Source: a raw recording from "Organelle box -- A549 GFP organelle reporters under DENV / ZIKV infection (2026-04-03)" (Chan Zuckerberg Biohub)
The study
Live A549 human lung adenocarcinoma cells, each well carrying one GFP-tagged organelle marker, were imaged in 3D on a spinning-disk confocal every 6 hours, in dengue-infected, Zika-infected and two uninfected control wells. The collection allows organelle reporters to be compared across these conditions.

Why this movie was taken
It is one of 9 fields from the dengue well (C6) with this marker, not chosen for what it shows, and it may be uneventful. Left panel: GFP-tagged MAP1LC3B, a marker for autophagosomes, as a maximum projection that may not span the cells' whole depth, shown with gamma 0.7 and fixed contrast; the brightest parts can saturate. Right panel: label-free phase of the same field, one plane. Scale 0.352 µm per pixel. There are only 4 frames, at 0, 6, 12 and 18 h after the first; filming began a few hours after virus was added, at an unstated dose. No channel reports which cells are infected. Cells can move, divide or detach unseen between frames. Bleaching, drift and focus are uncorrected. Fields of one well may overlap and are not independent replicates.

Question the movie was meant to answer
Do the distribution and brightness of GFP-MAP1LC3B, and the shape and number of the cells, change over 18 h in a dengue-treated well, and if so how?

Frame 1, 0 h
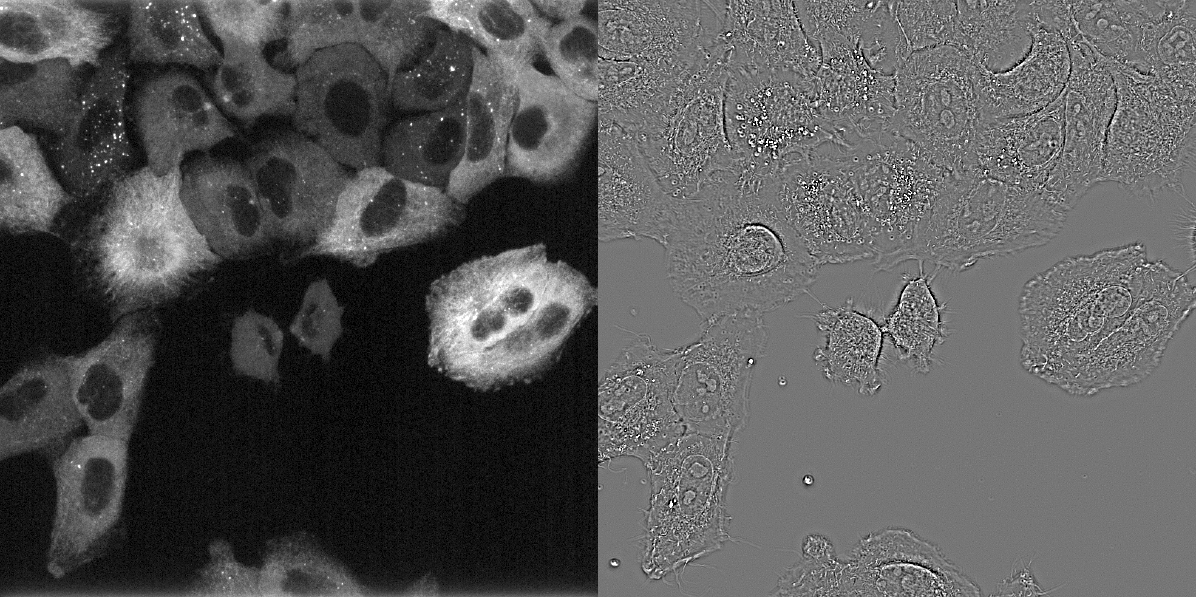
These A549 cells carry GFP-MAP1LC3B, a reporter of autophagy, in which a membrane grows around cytoplasmic cargo, closes as an autophagosome and fuses with lysosomes. From other work, unlipidated LC3 is diffuse, whereas LC3 coupled to phosphatidylethanolamine sits on autophagic membranes and shows as puncta. Puncta can accumulate because more form or because fewer are cleared, so their number alone does not measure flux. Dengue replicates on remodelled ER and in other cells induces autophagy that breaks down lipid droplets [PMC3185800]; the series asks whether the reporter and the cells change as infection may spread.

A few hours after virus addition, most of the reporter is still diffuse in the cytoplasm and weaker in the nuclei, so much of it is probably unlipidated. Puncta are abundant in only a few cells of the upper sheet, and not in proportion to overall brightness, which varies widely and probably reflects reporter expression. Fibrous texture in the brightest cells could reflect LC3's known microtubule binding [PMC2843706]. The culture is proliferating. One bright cell at the sheet margin is domed at its centre over a flat skirt, with radiating reporter and no clear nuclear void, so it is probably in mitosis; two small neighbours touching at a narrow contact are probably recent daughters. One large bright cluster holds several nuclear profiles. Nothing here identifies infected cells, so basal autophagy could explain the puncta.

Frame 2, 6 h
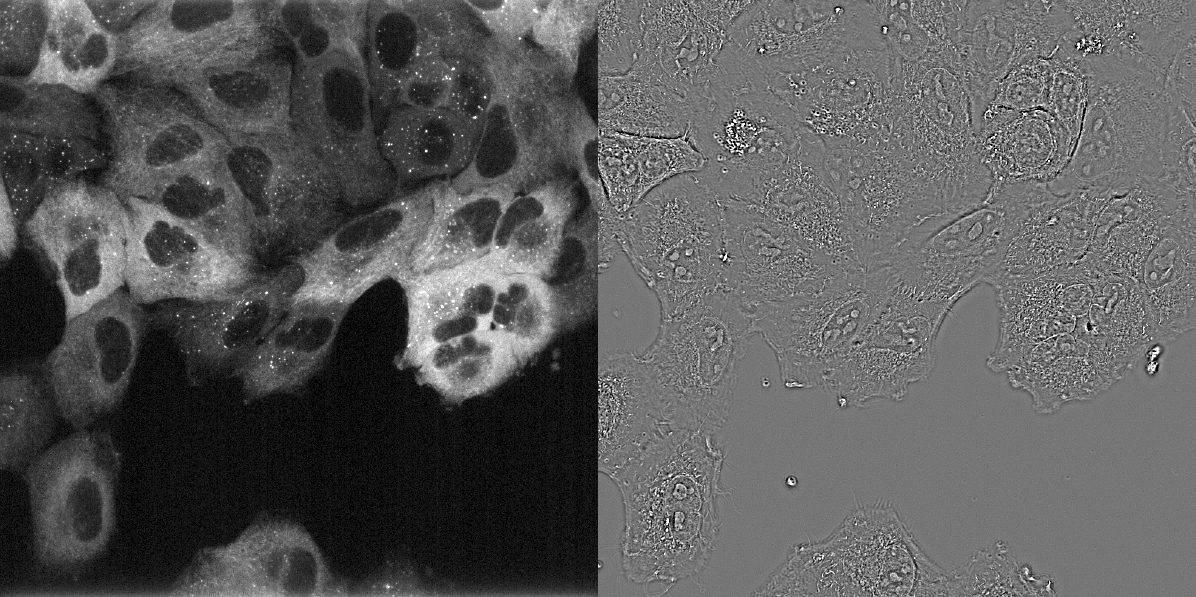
Autophagic structures now mark more of these cells. GFP-MAP1LC3B puncta, sparse at 0 h outside a few cells, appear in bright cells at the sheet margin and in the bright cluster, often grouped beside nuclei, and their density rises by roughly a quarter. This fits autophagosomes gathering near the microtubule-organizing centre, where lysosomes concentrate, but faster formation, slower clearance or a focus change could each contribute. Much of the reporter remains diffuse, and overall brightness shows no uniform shift.

Cells have probably divided and are closing open substrate. Where the domed bright cell stood at 0 h, two similarly bright cells meet along a straight border with a small dense remnant on it, as expected of daughters after cytokinesis; one has a lobed nucleus. The pair of small cells has probably spread into the flat, dim, punctate pair now at the margin. The sheet has moved forward, the isolated bright cluster appears to have joined it, and cells cover about 70% of the field, up from nearly 60%. The cluster shows more nuclear profiles, some lobed, in what look like closely packed cells, so division, abnormal mitosis or rearranged neighbours could explain them. There is no widespread rounding or loss, and without infected-cell labels, dengue, crowding and nutrient changes remain possible causes of the puncta.

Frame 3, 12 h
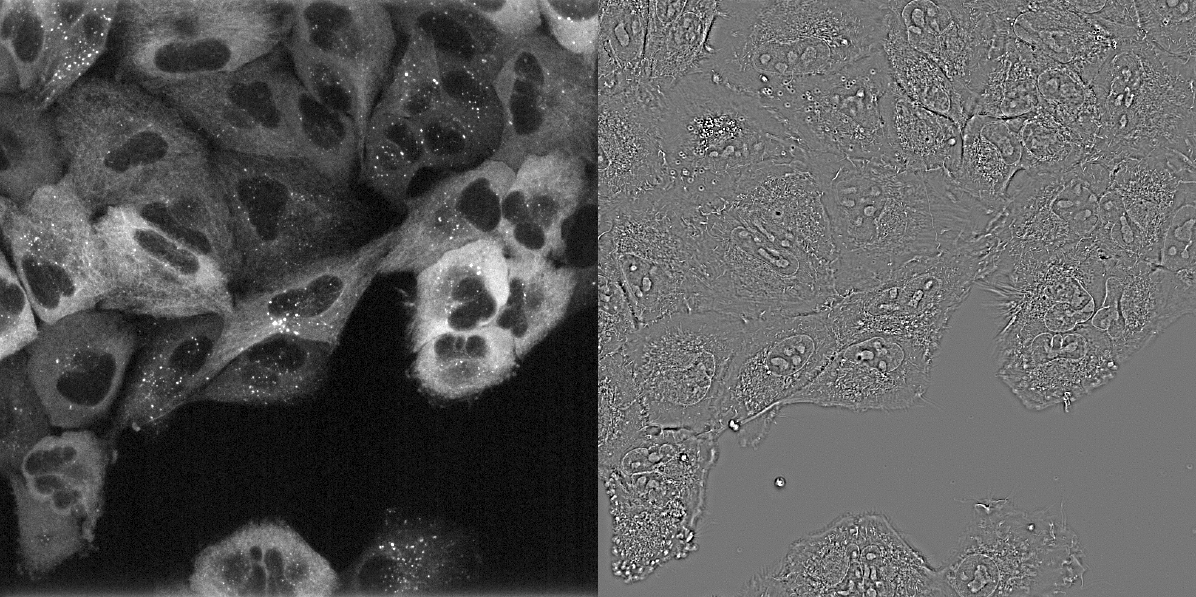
Autophagic structures become more abundant across the sheet, but unevenly: puncta density rises again, by about a fifth, while individual cells go separate ways. A bright, now spindle-shaped margin cell, probably the one that held few GFP-MAP1LC3B puncta at 6 h, packs large bright puncta beside its nucleus, consistent with autophagosomes gathering or persisting near lysosomes. Its two dim neighbours stay punctate. Yet one of the two bright probable daughters, dotted with puncta at 6 h, now shows about half as many, over a fibrous cytoplasm, suggesting that they were cleared or left the imaged depth, while the other has gained some. Diffuse reporter still dominates most cells.

Cells on the left have closed a gap, but the main open area remains. The bright cluster has pulled back its free edge, leaving probable retraction fibres in phase, and its closely packed cells have lobed or multiple nuclei. Lobed nuclei also appear in isolated cells below, where they were smoother or less evident; one smooth oval nucleus at 6 h is probably now two lobed nuclei in a single cell. Failed cytokinesis or abnormal mitosis is a possible cause, and neither needs infection: A549 cells in the uninfected wells also carry lobed and multiple nuclei. There is still no widespread death, and dengue cannot be singled out.

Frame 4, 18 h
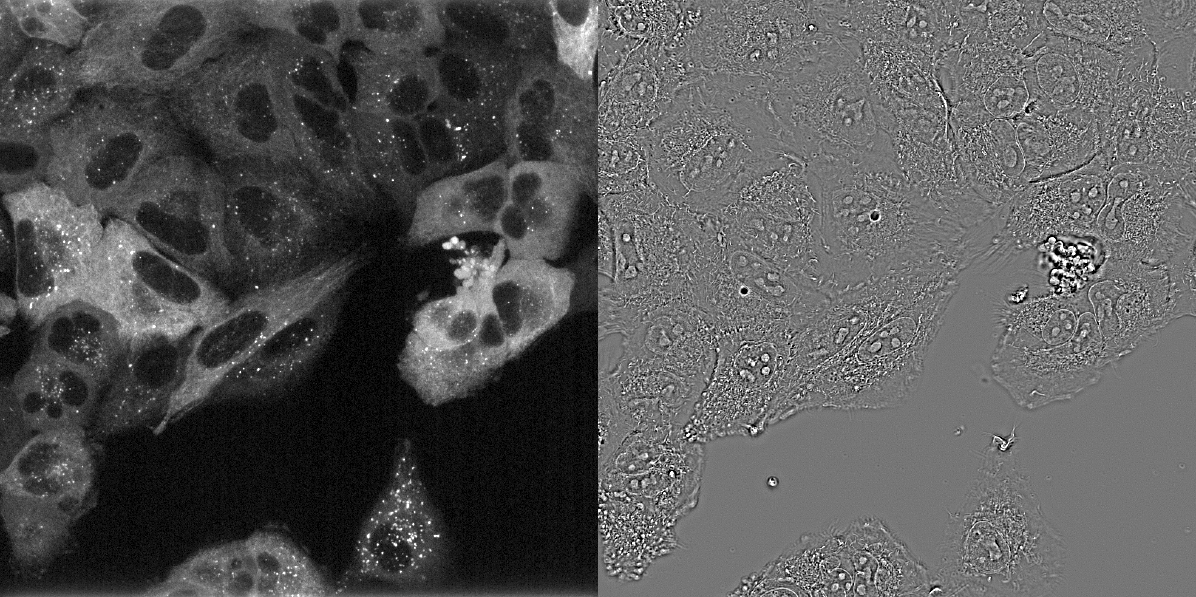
At least one cell in or beside the bright cluster has probably died by apoptosis. Where part of a bright cell with a lobed nucleus lay at 12 h, GFP-MAP1LC3B now fills a clump of rounded fragments that are highly refractile in phase, as expected of blebbing and apoptotic bodies. This brightness probably reflects packaged cytoplasm rather than autophagosomes. Several intact nuclei remain beside the clump, so which cell died is uncertain. Failed mitosis or infection could have triggered the death, but a single event settles neither.

Autophagic structures become more abundant again across the sheet, where puncta density is now nearly twice that at 0 h, although the diffuse reporter has dimmed by about a quarter, which bleaching or spreading could explain. Cells still differ. The spindle cell has lost most of its dense juxtanuclear cluster, so those structures were probably cleared or dispersed, or left the imaged depth. Puncta have increased in both bright cells on the left and in two sets of nuclei below them, each around its own punctate cluster, which are either daughters or one multinucleate cell. The dim isolated cell, already punctate, has moved further into view, tapered and packed with puncta. Most reporter remains diffuse, and the open area has not closed. Puncta also rose in some uninfected fields, so the increase does not by itself indicate dengue.

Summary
In autophagy, LC3 moves from a diffuse cytoplasmic pool onto membranes that enclose cargo and then fuse with lysosomes. GFP fades in acid, so puncta probably report mainly autophagosomes not yet acidified. They accumulate when formation rises or clearance slows. At 0 h most GFP-MAP1LC3B was diffuse, with abundant puncta in only a few cells, and a domed bright cell at the margin was probably in mitosis. By 6 h puncta marked more cells, often beside nuclei, two abutting bright cells had probably arisen from that division, and the sheet had spread over open substrate. By 12 h puncta were more abundant still, but cells differed: a spindle-shaped margin cell packed them beside its nucleus while a bright neighbour lost about half. By 18 h the spindle cell had lost most of its cluster, many other cells had gained puncta, and a dim isolated cell was densely punctate. Nuclei became lobed or multiple in more cells from 6 h onward. A cell in or beside the bright cluster had broken into refractile fragments by 18 h, probably through apoptosis. Most other cells stayed adherent.

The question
The movie answers partly. The reporter's distribution changes: in the sheet, puncta density rises at every step, from about 8.5 to 15 per 1000 µm², on top of cell-to-cell gains and losses. Most reporter stays diffuse, and its mean brightness falls by about a quarter, mostly after 6 h, which bleaching or spreading could explain. Cells spread, crowd and taper, covering about 58% of the field at 0 h and 70–74% later, and many nuclei become irregular. Cell number shows no large loss; there is one probable division and one probable death, but movement across the field edges and unseen divisions prevent a firm count. Puncta rose in all three dengue fields compared, including this one. They also rose, less strongly, in two of three uninfected fields and stayed flat or fell in the third, and lobed or multiple nuclei occur in uninfected cells from 0 h. So few fields, from one dengue well, allow a dengue contribution without showing one; time in culture and crowding remain alternatives. Infected cells are not labelled, and puncta number cannot give flux.

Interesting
1. Nuclei become lobed or multiple. A smooth oval nucleus in a lower-left cell at 6 h is probably two lobed nuclei in one cell at 12 h, and a cell above it with one indented nucleus at 12 h is probably two nuclear groups at 18 h. Failed cytokinesis, recent division or nuclear fragmentation could explain these. The shape change is fairly certain, its cause is not, and similar nuclei in uninfected wells argue against a specifically viral effect. Frequent imaging with a histone marker in infected and control wells would separate them.

2. The most punctate cell at 18 h has weak diffuse reporter, well under half that of the brightest cells, yet roughly a fifth of its signal lies in puncta, against a few percent in the other cells measured. Puncta therefore do not simply follow expression. Dim, densely punctate cells also occur in an uninfected well, so infection is not required. I am confident of the mismatch but not of its meaning. Bafilomycin, a tandem mCherry-GFP-LC3 reporter and staining for viral NS3 would test flux and infection.

3. Some upper-sheet cells hold dense refractile granules in phase at 0–12 h, without matching GFP-MAP1LC3B puncta, and these are inconspicuous by 18 h. They could be lipid droplets later consumed, or vacuoles; cell movement or focus may explain their loss. Confidence is low. Lipid dye with LC3 and lysosome markers, with and without lipase or autophagy inhibitors, would test this.

